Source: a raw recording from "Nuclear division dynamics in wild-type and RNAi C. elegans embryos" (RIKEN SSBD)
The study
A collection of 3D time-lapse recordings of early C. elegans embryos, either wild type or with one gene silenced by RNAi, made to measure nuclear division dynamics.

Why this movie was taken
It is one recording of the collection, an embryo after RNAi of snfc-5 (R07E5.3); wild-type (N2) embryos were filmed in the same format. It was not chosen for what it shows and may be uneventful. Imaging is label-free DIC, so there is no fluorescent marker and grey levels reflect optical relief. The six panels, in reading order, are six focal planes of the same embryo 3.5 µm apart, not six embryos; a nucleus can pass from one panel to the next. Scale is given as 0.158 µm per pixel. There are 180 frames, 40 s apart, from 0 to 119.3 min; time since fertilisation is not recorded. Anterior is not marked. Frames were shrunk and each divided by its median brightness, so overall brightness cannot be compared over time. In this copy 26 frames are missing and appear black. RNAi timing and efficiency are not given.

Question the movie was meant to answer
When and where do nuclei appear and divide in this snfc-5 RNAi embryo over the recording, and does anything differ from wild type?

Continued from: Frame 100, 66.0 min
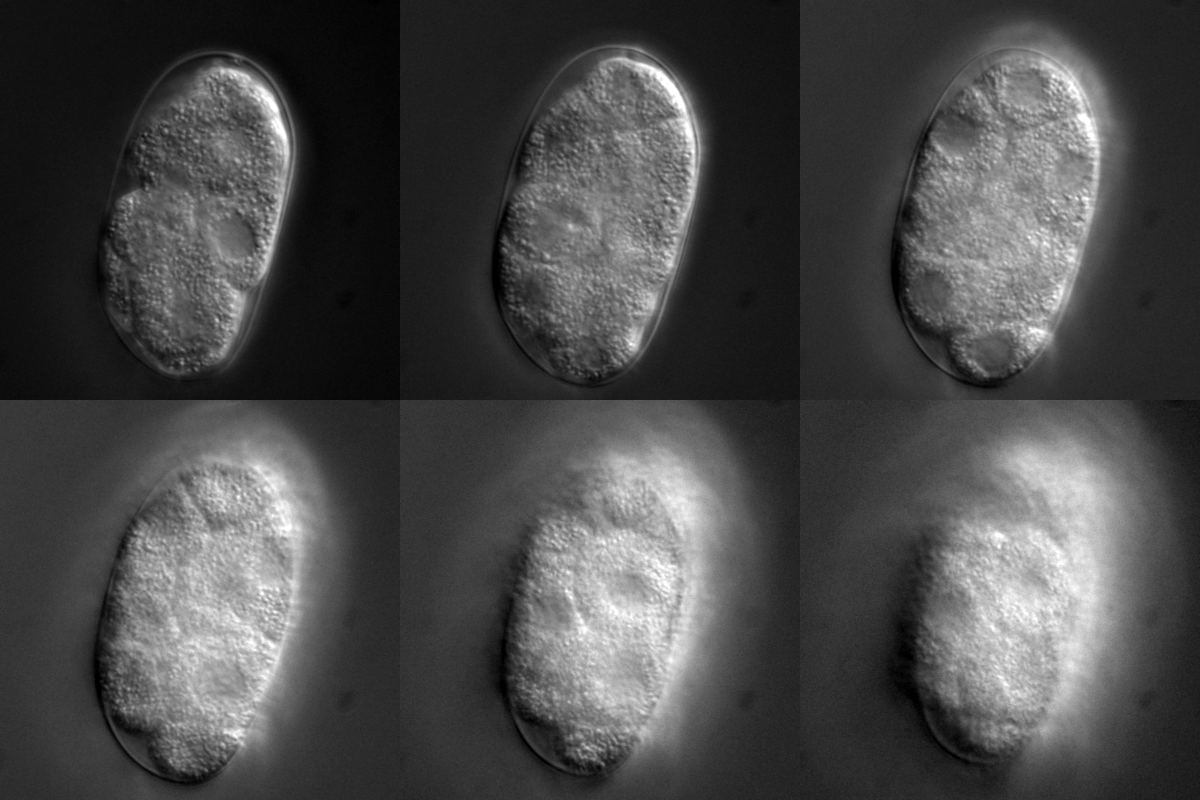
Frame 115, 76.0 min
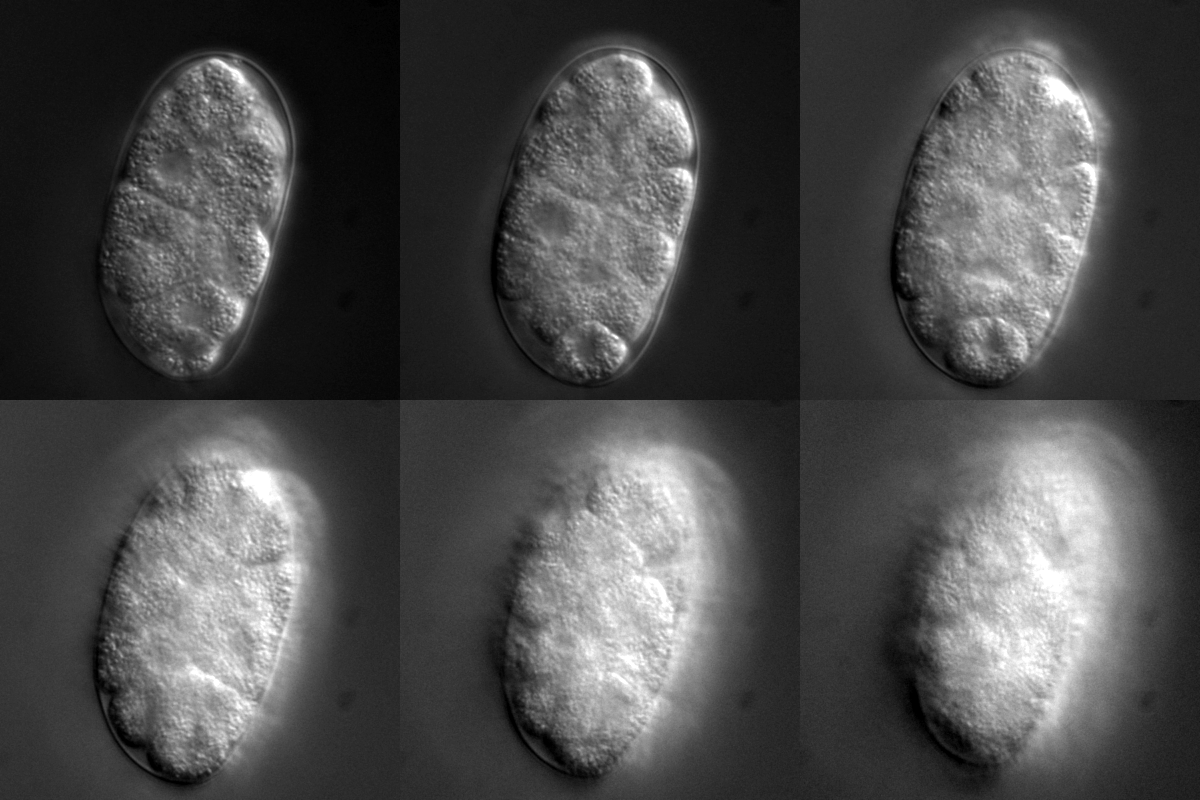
The AB lineage runs another cycle and is cleaving again, while MS and E finish dividing. AB nuclei stay sharp at the anterior end and in deeper planes through 72.6 min, but most are lost by 74.6 min, probably through envelope breakdown. By 76.0 min several clefts scallop the anterior tip and one flank. This is about 16–17 min after the previous AB cleavage and fits eight AB cells heading toward sixteen, though I cannot count each separation.

A shallow posterior lobe appears by 68.0 min and later shows a sharp nucleus, probably E's posterior daughter, although a C daughter is possible. A deep posterior-flank lobe that separates at 70.6–72.6 min may be C dividing after MS and E.

P3 keeps its nucleus longest. It rounds up by 74.6 min, and at 76.0 min its clearing looks smaller and less even, so it may be entering mitosis. This order resembles wild type, with no clear snfc-5 defect.

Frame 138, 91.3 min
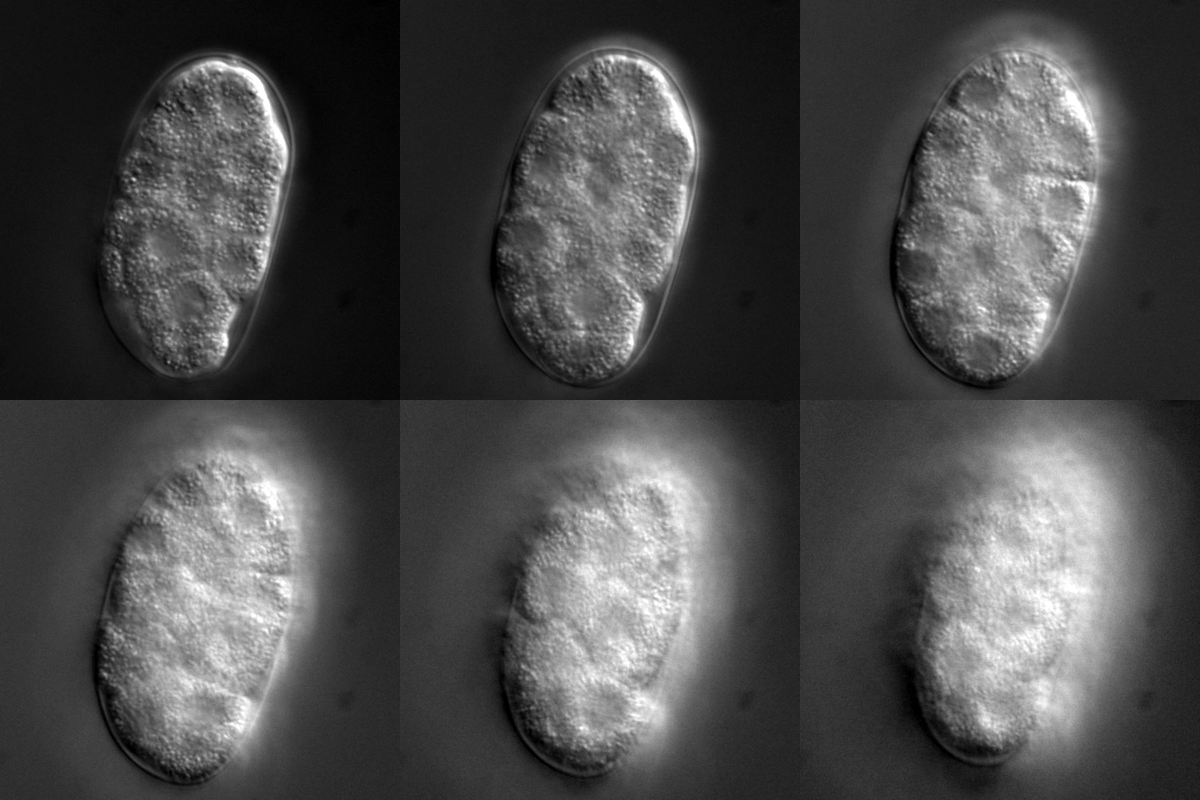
The AB lineage completes its latest round of division and re-forms nuclei, taking the embryo probably into the mid-twenties of cells, though not every cell can be counted. Soft clearings at 84.0 min become sharper round nuclei by 86.0 min and persist to 91.3 min. The cells fill the anterior clefts seen at 76.0 min, probably as mitotic rounding relaxes. A large nucleus on one flank is lost between 84.7 and 86.0 min, perhaps an MS daughter entering mitosis about 20 min after MS did.

P3 divides. Its nucleus is gone by 77.3 min, when a small lobe buds at the posterior tip in the shallow plane; cleavage itself falls in the unrecorded interval to 79.3 min. A smoothly outlined cell with a new nucleus then lies at the tip and shows a clear nucleus by 84.0 min. It could be P4 or D; C descendants lie nearby.

A large shallow posterior nucleus, probably Ep's, stays intact and begins to shift deeper at about 90–91 min. A second one ahead of it, probably Ea's, enters the shallowest plane between 84.7 and 88.7 min, having been in no plane before. It may be moving inward from above the stack, an early hint of gastrulation, though a small embryo roll or focus shift could contribute. Neither has divided over 20 min after E did; in wild type, E daughters lengthen their cycle. No clear snfc-5 defect is evident.

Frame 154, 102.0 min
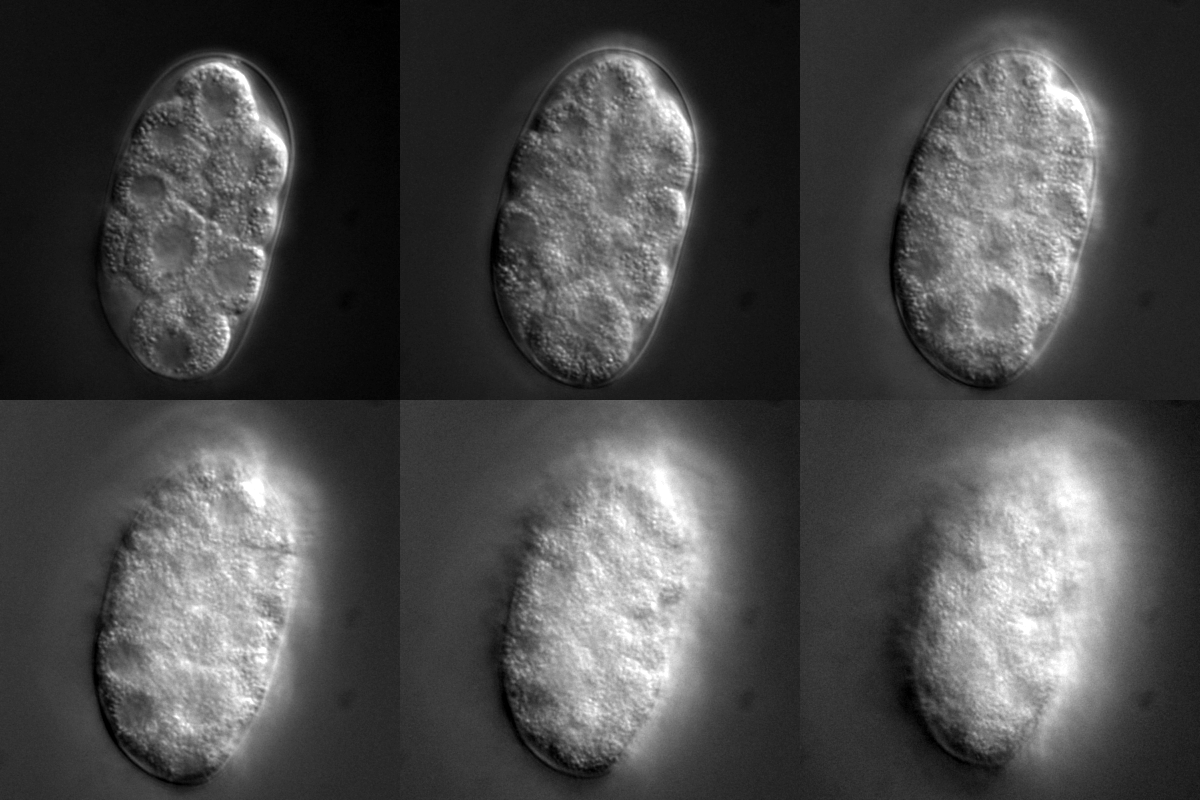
The embryo appears to be gastrulating: the probable Ep cell sinks inward as a smaller neighbour moves over it. Ep's large nucleus lies between the first and second planes at 91.3 min, fully in the second by 95.3 min and in the third, near the middle of the egg, from about 100.7 min: 5–7 µm in all. A posterior-tip nucleus, probably P4's, moves the opposite way and becomes shallow by 98.6 min, which argues against simple focus drift, although local rolling of posterior cells could contribute. In wild type, Ea and Ep internalise from the 26-cell stage as myosin foci contract on their outer surfaces and neighbours extend to seal over them (PMC3583717).

Ea's nucleus stays in the shallowest plane. That does not place it at the surface: the egg is already about nine-tenths of its full width there, so some 7–9 µm of embryo probably lies above and unrecorded. Whether Ea is covered cannot be read.

Both E nuclei remain intact, supporting the lengthened cycle. Several deeper, presumably AB-derived, nuclei fade between 98.6 and 102.0 min as anterior cells become lobed and leave the shell, probably in mitosis. At roughly 25 min after the last AB cleavage, this fits wild-type cycle lengthening. No clear snfc-5 defect is evident.

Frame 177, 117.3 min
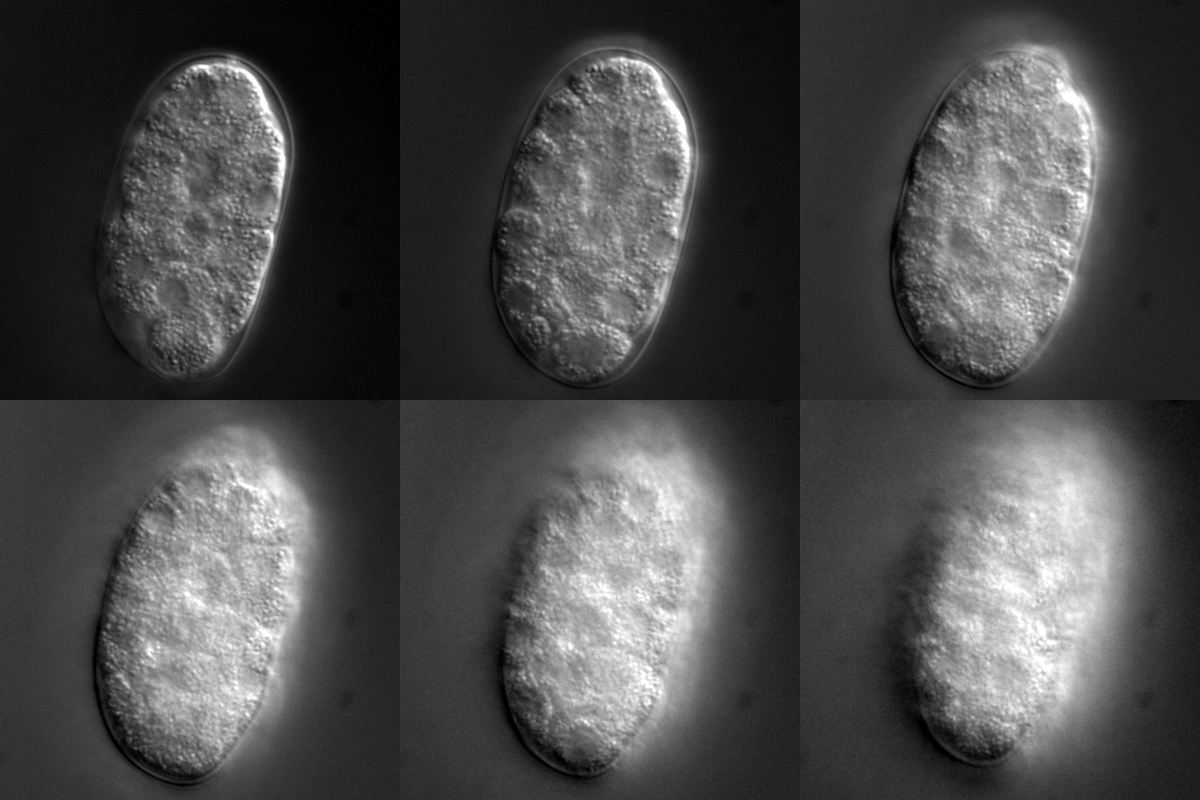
The embryo completes another AB round while its gut precursors, Ea and Ep, probably enter mitosis. From 104.6 min nuclei line the anterior flanks. The lobed outline then smooths by 112.0 min, consistent with AB daughters relaxing and spreading after division.

Ea's shallow clearing turns irregular at 104.0 min, pale by 104.6 min and is lost by about 106 min. Ep's stays crisp two planes deeper until 104.6 min, pales at 105.3–106.0 min and is not recognisable by 107.3 min, with no comparable nucleus deeper. Envelope breakdown in both, Ea slightly first and about 39 min after E's own breakdown, fits better than sinking alone. Other work gives Ea and Ep a cycle of 40–42 min against 22–24 min for the MS daughters (PMC4152275). Smaller central clearings at 112.0–117.3 min may be daughter nuclei, though neighbours could supply them.

Ep was near the middle of the egg when it entered mitosis. Ea lay higher, but probably still some 7–9 µm below the egg's surface. In wild type both are normally internal before dividing; whether Ea was covered lies above the recorded planes, so neither normal ingression nor a defect is shown.

Presumed P4 keeps a clear nucleus to 112.0 min and shifts about one plane deeper. Its distinct outline persists at 117.3 min, but ingression is not established. No definite snfc-5 defect is shown.

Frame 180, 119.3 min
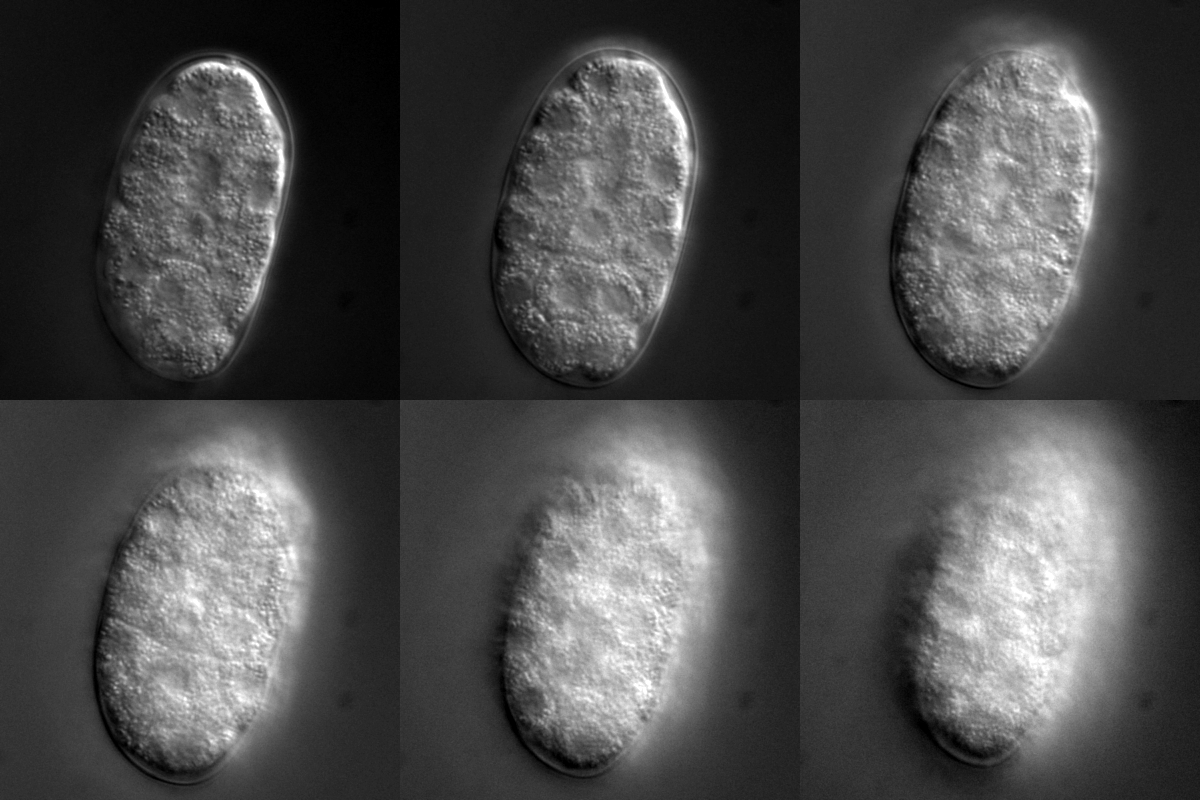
The posterior cells are rearranging, and one may be dividing, while many AB descendants keep interphase nuclei. The presumed P4 starts with a rounded outline at the posterior tip. That outline fades between 118.0 and 119.3 min, and a small cleft appears at the tip in the second plane. This could be a germline-precursor furrow, or neighbours closing over as it sinks; two minutes cannot decide.

Just ahead of it, a cell's clearing moves inward from the flank and broadens across the egg, and by 119.3 min a continuous boundary curves in front of it. It may be preparing to divide transversely, though a shift in packing could expose a wider section of it. Smaller clearings along the flanks and midline remain or sharpen, consistent with interphase growth.

The recording ends without showing gastrulation complete: whether Ea was covered lies above the shallowest plane. No snfc-5 defect is evident here. With unknown knockdown and maternal SWI/SNF possibly persisting, that does not show the protein is dispensable.

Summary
The zygote turns one polarised cell into different lineages through timed, often unequal divisions, probably driven largely by maternal products. Actomyosin polarises the cortex, and microtubule forces presumably move nuclei and spindles. Pseudocleavage deepens by 3.3 min, and the pronuclei meet near 8.0 min in the posterior half. They then centre and turn by 10.7 min. The first furrow starts by 16.0 min and is nearly closed at 17.3 min, leaving larger AB and smaller P1.

AB enters mitosis about two minutes before P1, and four cells exist by 34.0 min. ABa and ABp cleave around 44–46 min. EMS loses its nucleus near 47 min and P2 near 51 min, cutting off P3 by 52 min. AB cells cleave again near 59 and 76 min, with MS and E entering mitosis between, near 66 min, and P3 near 77 min. Another AB mitosis begins around 98.6–102 min.

Cells repeatedly round, then spread back against their neighbours. From about 90 to 102 min the probable Ep cell sinks inward, suggesting gastrulation. The probable E daughters lose their nuclei between 104 and 107 min.

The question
The movie answers this largely. Pronuclei appear by 1.3–3.3 min, AB and P1 form at 16–19 min, and the four-cell nuclei are re-forming or complete at 36.0 min. AB daughters, then EMS, then P2 divide from 43 to 52 min; at 66.0 min MS and E are probably in mitosis while P3 keeps its nucleus. First anaphase and P3's cleavage itself fall in short unrecorded gaps. After about 59 min lineage names are inferred, cells cannot all be counted, and probably 7–9 µm of embryo above the shallowest plane is never seen.

I saw no definite difference from wild type. Successive AB cleavage bursts, timed from peaks of movement, are 13.3, 15.4, 17.3 and 24.7 min apart; in four wild-type embryos filmed in the same format they are 12.6–14.0, 14.0–15.4, 16.6–17.3 and 24.0–25.4 min. The two-minute AB–P1 lag also matches. Temperature and knockdown are unknown, so one embryo cannot show that SNFC-5 is dispensable; its RNAi is embryonic lethal in other work (PMC9945973), so defects may come later or elsewhere.

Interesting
1. The probable Ep sinks 5–7 µm to the middle of the egg (about 90–102 min), while the probable Ea enters the shallowest plane at 85–89 min and stays there until it loses its nucleus. That plane is well inside the egg, so Ea may be ingressing too; staggered ingression or local rolling would fit, and a defect is not shown. Both E daughters lose their nuclei about 39 min after E did, close to the 40–42 min wild-type cycle (PMC4152275). Confidence in Ep's movement is moderate; in Ea's, low. Film membrane, histone and end-3 reporters through the full depth in control and RNAi embryos, with non-muscle myosin labelled.

2. The four cells roll inside a stationary shell (42.0–44.7 min) as AB daughters divide, carrying P2's nucleus about 7 µm. In one wild-type embryo filmed the same way, P2's nucleus shifts by a similar one to two planes at the same stage, so the roll is probably not an RNAi effect. Spindle elongation or the chiral cortical flows known in dividing AB cells (PMC7394549) may tip the packing. The roll is fairly certain; its cause is not. Track labelled cortical myosin and spindles, and compare embryos without shells.

3. AB cleavage intervals lengthen from about 13 to 25 min, on the same schedule as wild type. Limiting maternal replication factors or smaller cells could slow cycles. Confidence in the trend is high, and these data give no sign of a SNFC-5 contribution larger than about a minute per cycle. Compare histone- and PCNA-labelled lineages at controlled temperature, measuring SNFC-5 depletion and cell volume.

